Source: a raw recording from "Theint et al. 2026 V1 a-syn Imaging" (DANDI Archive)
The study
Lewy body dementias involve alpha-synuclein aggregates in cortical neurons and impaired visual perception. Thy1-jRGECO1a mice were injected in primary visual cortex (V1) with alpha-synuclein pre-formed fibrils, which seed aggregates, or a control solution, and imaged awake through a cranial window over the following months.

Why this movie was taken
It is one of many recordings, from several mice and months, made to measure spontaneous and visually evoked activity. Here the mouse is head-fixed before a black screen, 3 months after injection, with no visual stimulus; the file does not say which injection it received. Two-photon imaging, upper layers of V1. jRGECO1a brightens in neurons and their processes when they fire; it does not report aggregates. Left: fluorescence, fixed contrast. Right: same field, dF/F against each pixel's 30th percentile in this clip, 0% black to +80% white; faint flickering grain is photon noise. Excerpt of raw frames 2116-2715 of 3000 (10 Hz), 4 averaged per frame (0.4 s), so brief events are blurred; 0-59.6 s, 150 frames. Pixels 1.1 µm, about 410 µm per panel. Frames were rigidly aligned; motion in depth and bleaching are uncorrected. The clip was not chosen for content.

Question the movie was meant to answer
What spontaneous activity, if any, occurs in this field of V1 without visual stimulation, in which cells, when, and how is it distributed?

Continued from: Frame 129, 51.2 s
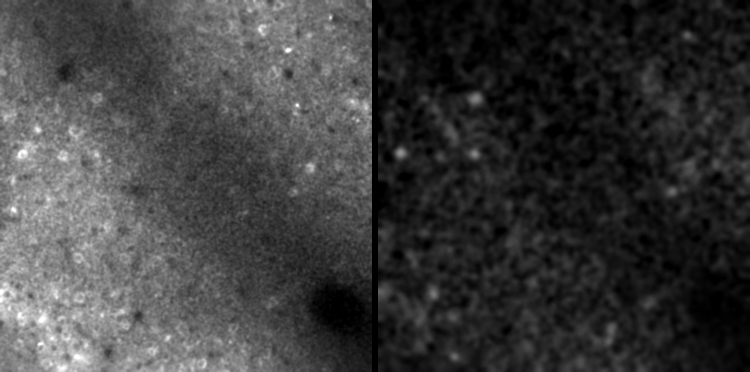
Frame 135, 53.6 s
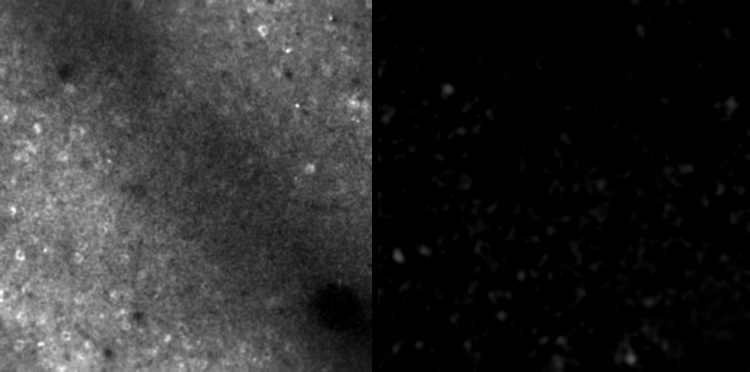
V1's shared signal flickers and then nearly vanishes by 53.6 s, while a few neurons fire selectively. The neuropil is lower at 51.6 s, up at 52.0 s, down again at 52.4 s, modestly raised until 53.2 s, then almost at its floor. The indicator can follow reversals on this timescale, so pulses of common input are possible. The rings stay where they are, which makes repeated depth shifts unlikely, but a field-wide change in light would also rise and fall like this. Three left-side somata stay raised through the first dip, which favours real firing before they fade.

A lower-left neuron gives the clearest burst: its ring is only weakly raised at 52.0-52.4 s, then becomes the strongest in the field at 52.8 s. At 53.2 s its signal is back to a low level with the ring still in place, and a neighbour roughly 30 µm away brightens for that one frame. The exchange looks like two neurons bursting in turn in an unchanged plane.

Near the shadow, one soma builds from 52.8 to 53.2 s as another joins it, perhaps through shared local input. Both fade with the final dimming, within the time calcium clearance needs.

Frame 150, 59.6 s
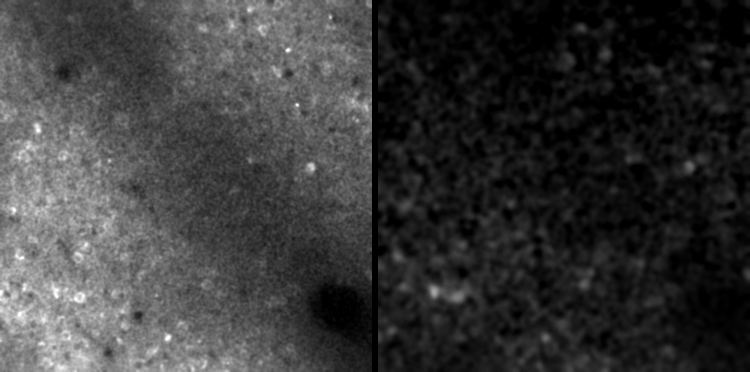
V1 ends the clip with sparse firing between brief, diffuse lifts. The neuropil is at its floor at 54.0 s, lifts across the field at 54.8 s, sinks again by 55.6 s, and dips once more at 58.0 s before recovering. The lower-left neuron that burst at 52.8 s is quiet at 54.0-54.4 s, bursts strongly at 55.2 s together with a cell about 110 µm above it, and is raised again at 56.0 and 57.2 s. The neighbouring rings and vessel profiles do not change, so renewed firing explains its returns better than a shifting plane, and the 52.8 s burst stands.

By 56.8 s two somata about 20 µm apart rise together, then fade. At 58.8 s the pair near the vessel shadow that was active together at 36.8 s rises together again, this time with the other partner stronger, which hints at a recurring shared input. By 59.2-59.6 s the neuropil is raised again, mainly in the lower half, and another lower-left pair and a soma beyond the vessel shadow are raised with it, probably through common input.

Across the minute, spontaneous activity is sparse, scattered and changing, with no travelling wave visible at this frame rate, and strongly active somata are several times rarer in the second half than in the first. The true strength of its shared rises remains uncertain.

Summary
Excitatory neurons in upper V1 generate activity without a visual stimulus through recurrent, thalamic and arousal-related input. Spikes admit calcium and jRGECO1a reports it; in V1 of Thy1-jRGECO1a mice the signal halves in about 0.11-0.18 s [PMC6181368], so most bursts fade within a frame or two and a soma bright for longer has kept firing. Small, scattered and changing sets of neurons brightened: two strong somata at 0.0 s, a lower soma at 21.6-23.2 s, an upper left-edge cell at 39.2-40.0 s and an upper-right cell at 40.4 s. Some neighbours took separate turns, others rose together (36.8 and 58.8 s, the same pair). Strong somata became rarer: about 2.9 per frame at 17.6-29.2 s but 0.7 after 30.8 s, although a similar image plane at 8.8-13.2 s had 2.5. Over this, the neuropil rose and fell, with broad lifts around 2.4-4.0, 7.6-8.8, 13.6, 16.4, 19.2, 22.0, 30.0, 39.2, 42.8 and 51.2-52.0 s, and lows at 10.8, 32.0, 36.0, 42.0, 46.8, 54.0 and 58.0 s. The plane did move, around 4, 7.6-8.0, 13.6-17, 29.6-30.8 and 38.8 s, and those lifts are suspect. Elsewhere, and almost throughout the second half, the same rings stayed in place while the field swung by 10-15% within a frame. Common synaptic or arousal-linked drive could cause these swings, but inactive rings lost contrast too, so a change in light affecting the whole field is not excluded. No wave was visible, and aggregates cannot be seen.

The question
The movie answers this partly. Spontaneous activity occurs: sparse, mostly brief transients in scattered somata on both sides of the vessel shadow, with different cells active at 0.0, 22.8, 40.4 and 59.6 s. The best-supported cases are cells active against low neuropil (35.2, 40.0 s), a soma that dimmed at 10.0-10.8 s while its ring stayed visible, and a lower soma that burst repeatedly (18.4, 21.6, 22.8, 26.8 s). Diffuse rises recur irregularly (8.0, 13.6, 42.8, 51.2 s), and in other V1 recordings neuropil fluctuations are coherent over at least 200 µm [PMC5519560], but how much here is neuropil activity cannot be settled from this clip. A clip from another mouse shows field-wide swings at least as large, so they are not peculiar to this animal. The quiet at 32.0, 36.0 and 54.0 s is equally uncertain. Arousal is a guess without behaviour records; in darkness, V1 excitatory neurons were largely unresponsive to locomotion [PMC5030095]. The effect of fibrils cannot be judged from one clip with unknown injection.

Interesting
1. Some neighbouring somata peak separately (14.4 then 15.2 s; 52.8 then 53.2 s), while others recur as a pair (36.8, 58.8 s). Over the whole clip, cells 15-30 µm apart are on average weakly more correlated than distant ones (about 0.17 against 0.01), but this disappears once the local neuropil is subtracted. Confidence in either shared input or local decorrelation is therefore low. Longer recordings with careful neuropil separation would test it.

2. The whole field swings while the rings stay put (32.0, 42.8, 51.2 s), often with few strong somata. Subthreshold common input, or activity in axons and dendrites of cells outside the plane, could do this; so could changes in light reaching or leaving the tissue. Confidence is low. A static reference fluorophore, plus pupil and running records, would separate these.

3. A few compact bodies, including the lower left-edge cell, look filled rather than ringed and stay bright in fluorescence through the clip. That cell also brightens strongly (0.0, 8.0, 20.8 s), so it is a responsive neuron. It may simply be cut off-centre or express strongly. Nuclear filling was not seen with long jRGECO1a expression in mouse V1, although fluorescent deposits in lysosomes raise baseline there [PMC4846379]. Confidence is low. Z-stacks, repeated imaging and later staining for lysosomes and phosphorylated alpha-synuclein would distinguish them.

